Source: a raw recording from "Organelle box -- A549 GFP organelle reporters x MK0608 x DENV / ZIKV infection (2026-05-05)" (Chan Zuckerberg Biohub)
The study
Live A549 human lung adenocarcinoma cells carrying one GFP organelle marker and one mCherry virus reporter are imaged with or without infection, in DMSO (vehicle) or MK-0608, an inhibitor of viral genome replication.

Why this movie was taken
It is one field of many in a systematic collection and was not chosen for what it shows. Cells here received Zika virus and DMSO, no drug; the dose is not given. Other movies with this marker show the same well, uninfected cells in DMSO, and uninfected cells in MK-0608. Top left: GFP-TOMM20, mitochondrial outer membrane (maximum projection, possibly not the cells' whole depth). Top right: label-free phase, one plane. Bottom left: mCherry pAL17, a ZIKV translocation sensor, designed to change its location in the cell when cut by the viral protease (general knowledge, not in the record). Bottom right: merge, GFP green, mCherry magenta. Spinning-disk confocal, 0.353 µm per pixel. Four frames only, at 0, 6, 12 and 18 h after the first, which was a few hours after virus was added; cells can move, divide or detach unseen between frames. Contrast is fixed, gamma 0.7, and the brightest parts can saturate; bleaching, drift and focus are uncorrected.

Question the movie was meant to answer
Do the sensor's location, the mitochondria and the cells' appearance change over 18 h after Zika virus is added, and if so, when and in which cells?

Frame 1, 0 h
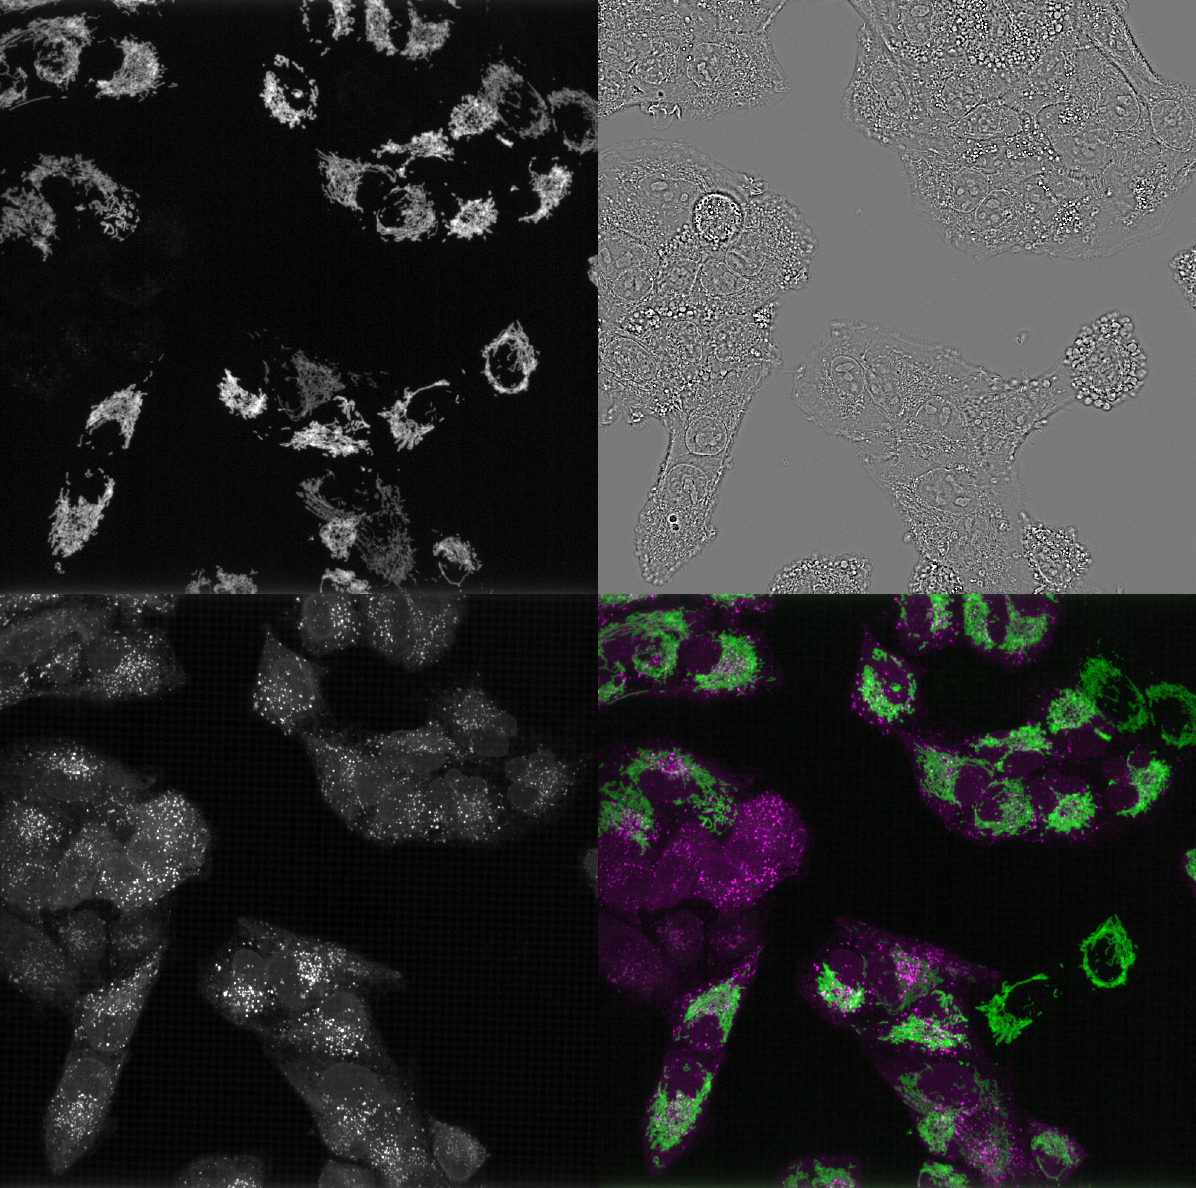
These A549 lung carcinoma cells have met Zika virus a few hours earlier, with no drug to block replication. In infected cells generally, the viral RNA is translated at the ER into a polyprotein that the NS2B-NS3 protease cuts. The sensor should change location when that protease cuts it, so it tests for viral translation and protease activity cell by cell, while TOMM20 shows whether the mitochondrial network is remodelled or breaks down.

For now, most cells look intact: they spread in cohesive islands with clear nuclei and nucleoli, and their mitochondria form dense tubular networks, often gathered to one side of the nucleus. The sensor is diffuse, with fine bright rims around some nuclei and many puncta. Rims would fit a partly ER-bound sensor; a published flavivirus reporter is anchored in the ER until cleavage frees a nuclear-targeted fragment (PMC9640912). No nucleus is strongly filled, so there is no clear sign of cleavage yet. Uninfected cells carry the same puncta, so these do not report infection; they may be aggregates or lysosomes. Several right-island nuclei are already multilobed, so lobing is partly a trait of these cells.

Expression is uneven. Part of the left island carries sensor with almost no TOMM20, and two neighbours at the end of the central island carry TOMM20 without detectable sensor, so they cannot report protease. One of these is heavily granular with a knobbly edge, and a rounded cell sits on the left island; early death, division or poor attachment could explain either.

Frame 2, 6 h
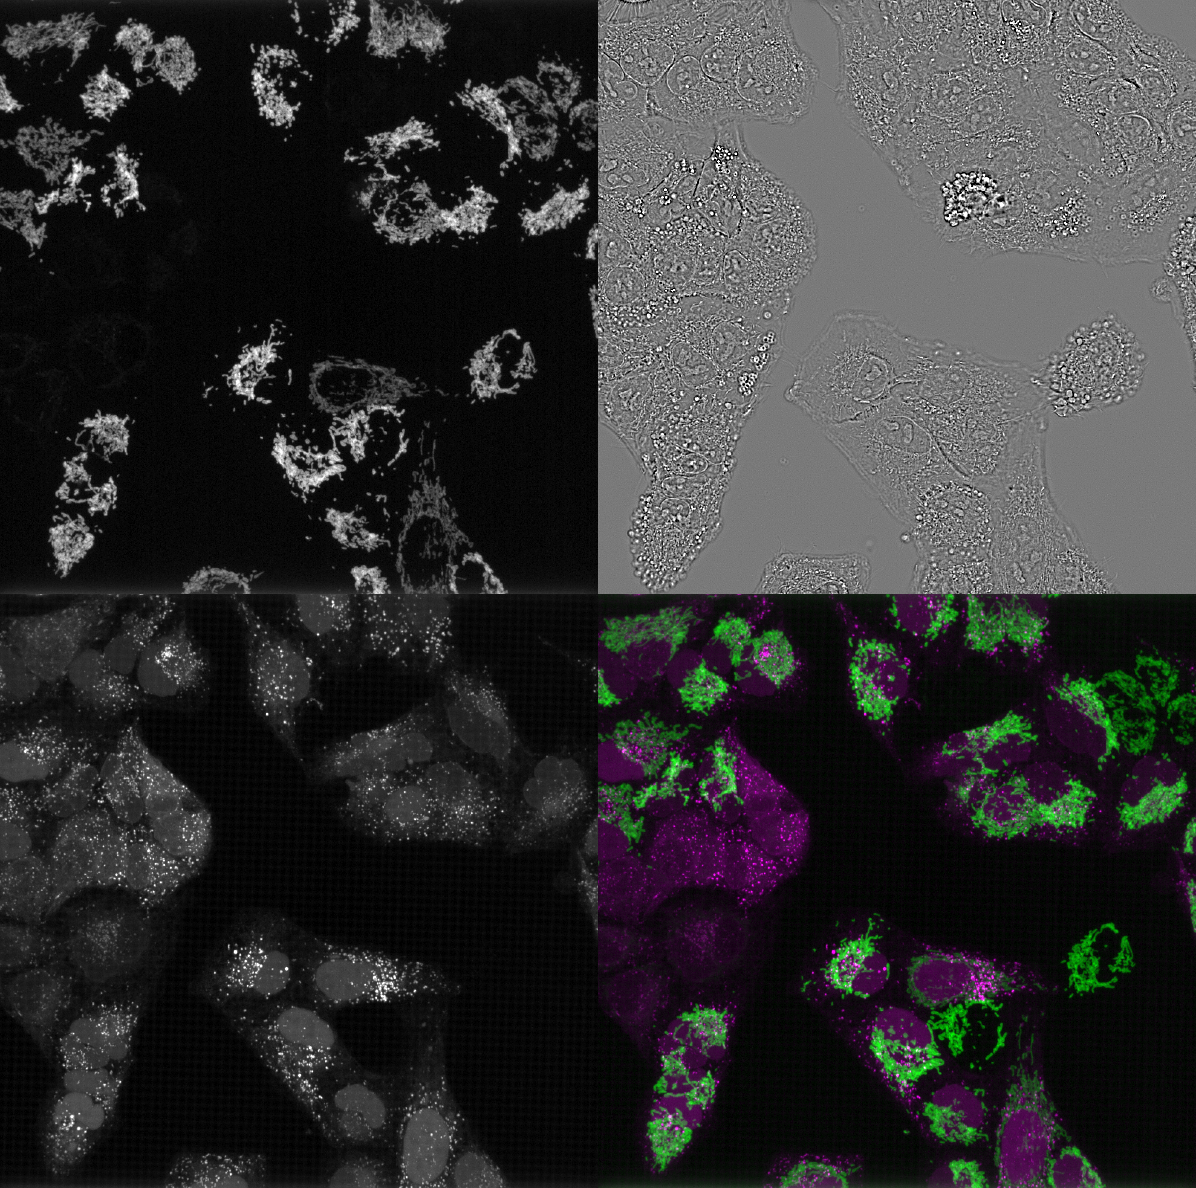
The sensor is moving into the nucleus in many cells, as expected if Zika NS2B-NS3 protease is now cutting it and freeing an mCherry fragment that can enter. In the central island, nuclei barely distinct from cytoplasm at 0 h are now smooth and filled, several times brighter than the cytoplasm; nuclei in the upper-left and right islands, at the left island's far side and in the lower-left group show the same. Uninfected cells in this series keep the sensor diffuse, so viral translation has very probably begun in these cells. The response is uneven: most TOMM20-poor cells in the left island remain diffuse, and the dimmest show at most a faint nuclear excess. Puncta persist, so they are probably not the cleavage signal.

One central-island nucleus and one in the lower-left group are now curved, each cupping a region of cytoplasm with mitochondria or puncta. This could be the start of a perinuclear viral compartment, although nuclear shape already varied at 0 h.

Mitochondria remain tubular and perinuclear in cells with filled nuclei, so no general fragmentation accompanies the shift. The knobbly TOMM20-only cell is slightly flatter and has kept its network, which weakens early death as its explanation. A compact granular body on the right island may be a dying or detaching cell.

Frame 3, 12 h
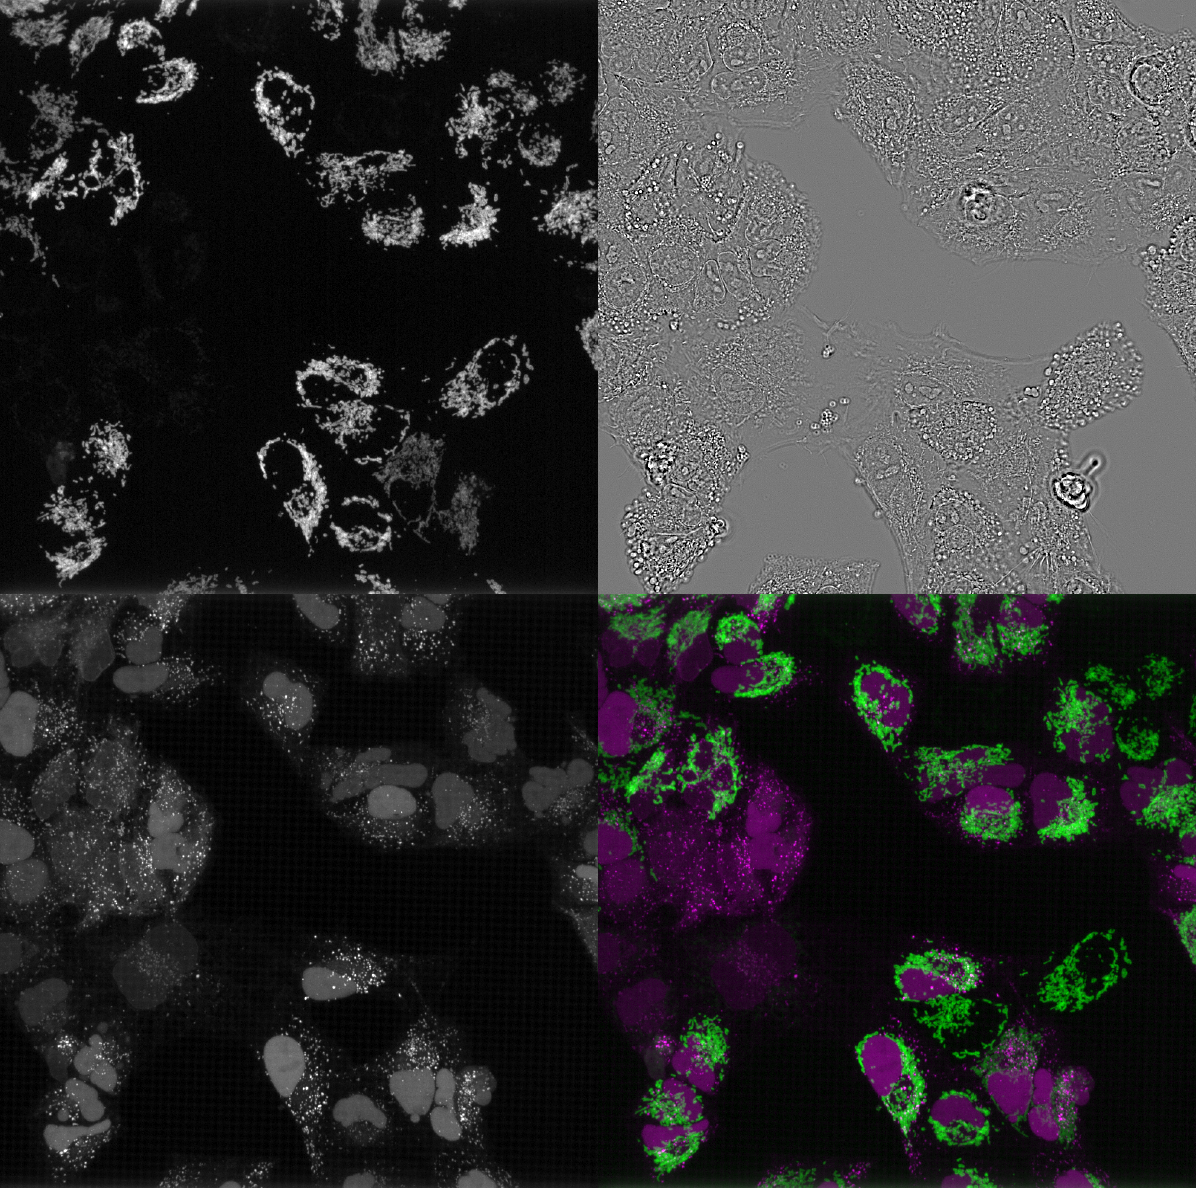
The sensor keeps shifting from cytoplasm to nucleus: nuclei in the central and right islands are brighter while the diffuse cytoplasmic signal around them has faded. That fits continued cleavage by viral protease rather than simply more sensor, and uninfected cells at this time show no such shift. More cells have joined in. Two nuclei at the margin of the TOMM20-poor left island now fill, nuclei on its far side are filled too, and two overlapping nuclei show faintly in the large dim cell or cell pair beneath it. Cells between these stay diffuse, so infection or its timing probably differs between cells.

More sensor-filled nuclei are indented or pushed aside, and in several central-island cells the mitochondria now ring the nucleus and an adjoining mitochondria-poor zone. Zika replication vesicles cluster on one side of the nucleus in A549 cells (PMC13288479), so these zones may be replication compartments; no ER or viral marker confirms it. The mitochondrial network also loosens, with shorter, more separate pieces in many cells. Uninfected networks stay dense, which makes this probably an effect of infection.

A compact refractile body beside the central island, refractile material on the lower-left group and a smaller remnant on the right island suggest scattered death, while most cells stay attached. The knobbly sensor-negative cell persists, its infection status still unreadable.

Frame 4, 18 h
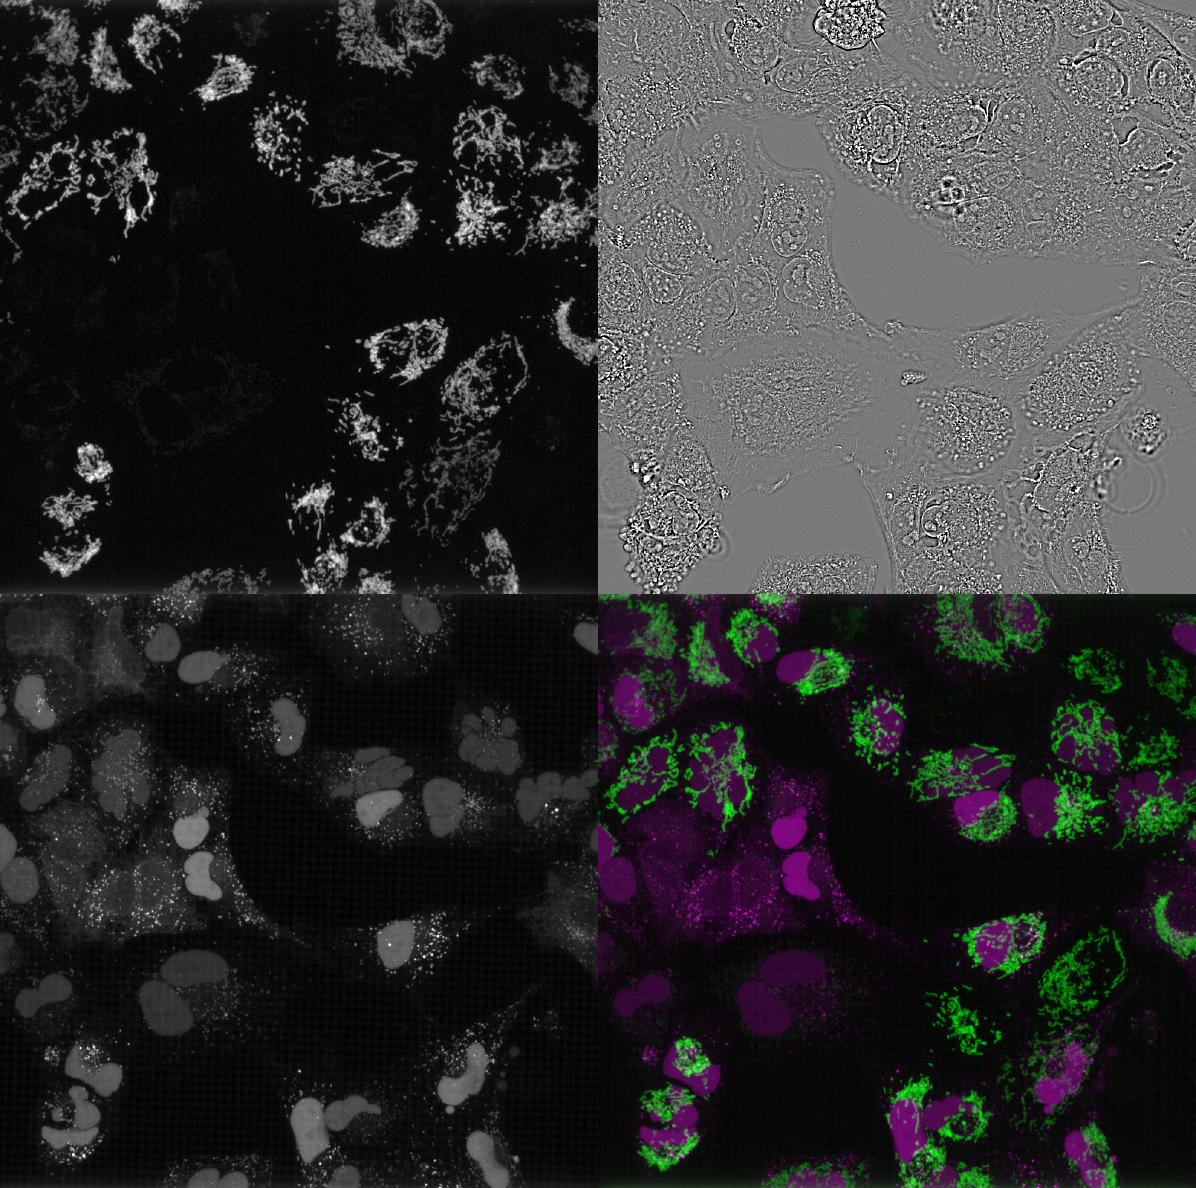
The sensor's nuclear shift deepens and reaches nearly all scorable cells. In the large, dim TOMM20-poor cell or cell pair beneath the left island, the two nuclei already faint at 12 h have nearly doubled in brightness, so weak expression hid its response rather than preventing it. At that island's margin, two nuclei now stand far above a cleared cytoplasm, while a cluster between them and the filled nuclei on its far side stays diffuse. Uninfected cells still show no filling at this time, so staggered infection or protease build-up is the likely reason for the spread in timing.

Several filled nuclei are kidney-shaped, and central-island cells keep mitochondria around both nucleus and an adjoining cleared zone, probably a perinuclear replication compartment pressing on the nucleus. Lower-left nuclei are contorted, with small separate sensor-filled bodies. The multilobed right-island nuclei continue a shape already present at 0 h, so virus need not have caused it. Mitochondria stay looser than at the start, as open strands in some cells and short pieces in others, including one sensor-negative cell; uninfected networks remain dense.

Sharp dark crevices now outline several right-island cells and nuclei, which may be retracting edges or large vacuoles; Zika can cause ER-derived vacuoles (PMC6971992). A blebbed, rounded cell at the upper edge and a ballooned remnant beside the central island add to scattered death. Most cells stay attached, including the sensor-negative knobbly cell, now flatter-edged.

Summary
Zika RNA is translated at the ER into a polyprotein, which the viral NS2B-NS3 protease helps cut. The sensor is designed to change location when that protease cuts it, reporting viral translation cell by cell; TOMM20 shows the mitochondria. At 0 h the sensor was diffuse with bright puncta, and no nucleus was strongly filled. By 6 h many nuclei, clearest in the central island, were several times brighter than their cytoplasm. By 12 h more cells had responded, including two nuclei at the left island's margin and, faintly, the dim cell or pair beneath it, and the diffuse cytoplasmic signal had faded. By 18 h these stood out strongly, while a cluster inside the left island stayed diffuse. This fits continued cleavage and nuclear entry of an mCherry fragment. Some nuclei were curved by 6 h, and from 12 h mitochondria ringed cleared zones beside indented nuclei, probably perinuclear replication compartments. From 12 h the mitochondrial networks were also looser and more broken. Death was scattered, and the islands kept spreading into open space.

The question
Largely answered. The sensor's location changes clearly: no strong filling at 0 h, nuclear in many cells by 6 h, stronger and wider at 12 and 18 h. In hand-picked nuclei the nuclear signal was about 1.5 times the cytoplasm at 0 h, 3 at 6 h, 5 at 12 h and 8 at 18 h. Onset falls between frames, so it is known only to within 6 h. Uninfected cells, in DMSO or MK-0608, keep a diffuse sensor throughout, and two other fields of the infected well repeat the shift, so infection is the likely cause, although each condition is one well. Mitochondria rearrange around cleared zones and, from 12 h, break into moderately shorter, more separate pieces; uninfected networks stay dense. Cell appearance changes late: dark crevices or vacuoles around several right-island cells at 18 h, and a few blebbed or refractile bodies. Sensor-negative cells cannot be scored.

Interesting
First, nuclear shape has two histories. Right-island nuclei are multilobed from 0 h and stay so, perhaps after failed mitosis, whereas other nuclei become curved or kidney-shaped beside a cleared zone between 6 and 18 h, as if pressed. The shapes are clear; the cause is uncertain. DNA, lamin and tubulin labels with frequent imaging, against uninfected cells, would separate these.

Second, cleared zones beside nuclei are ringed by mitochondria and sensor puncta in several central-island cells at 12 and 18 h. They may be replication compartments, which cluster on one side of the nucleus in Zika-infected A549 cells (PMC13288479), or a Golgi and lysosome cluster. I am confident in the zones, less in their identity. Staining for double-stranded RNA, NS3, ER, Golgi and LAMP1 would test this.

Third, a cluster inside the left island stays diffuse at 18 h while nuclei on both sides of it fill. A large island in another field of this well also fills mainly at its margin. Virus may reach exposed edges first, or these cells may resist through interferon signalling. This remains a weak lead, because the left island runs out of the field and its true edge there is unknown. Mapping response time against edge distance in many fields, with and without JAK inhibition, would test it.

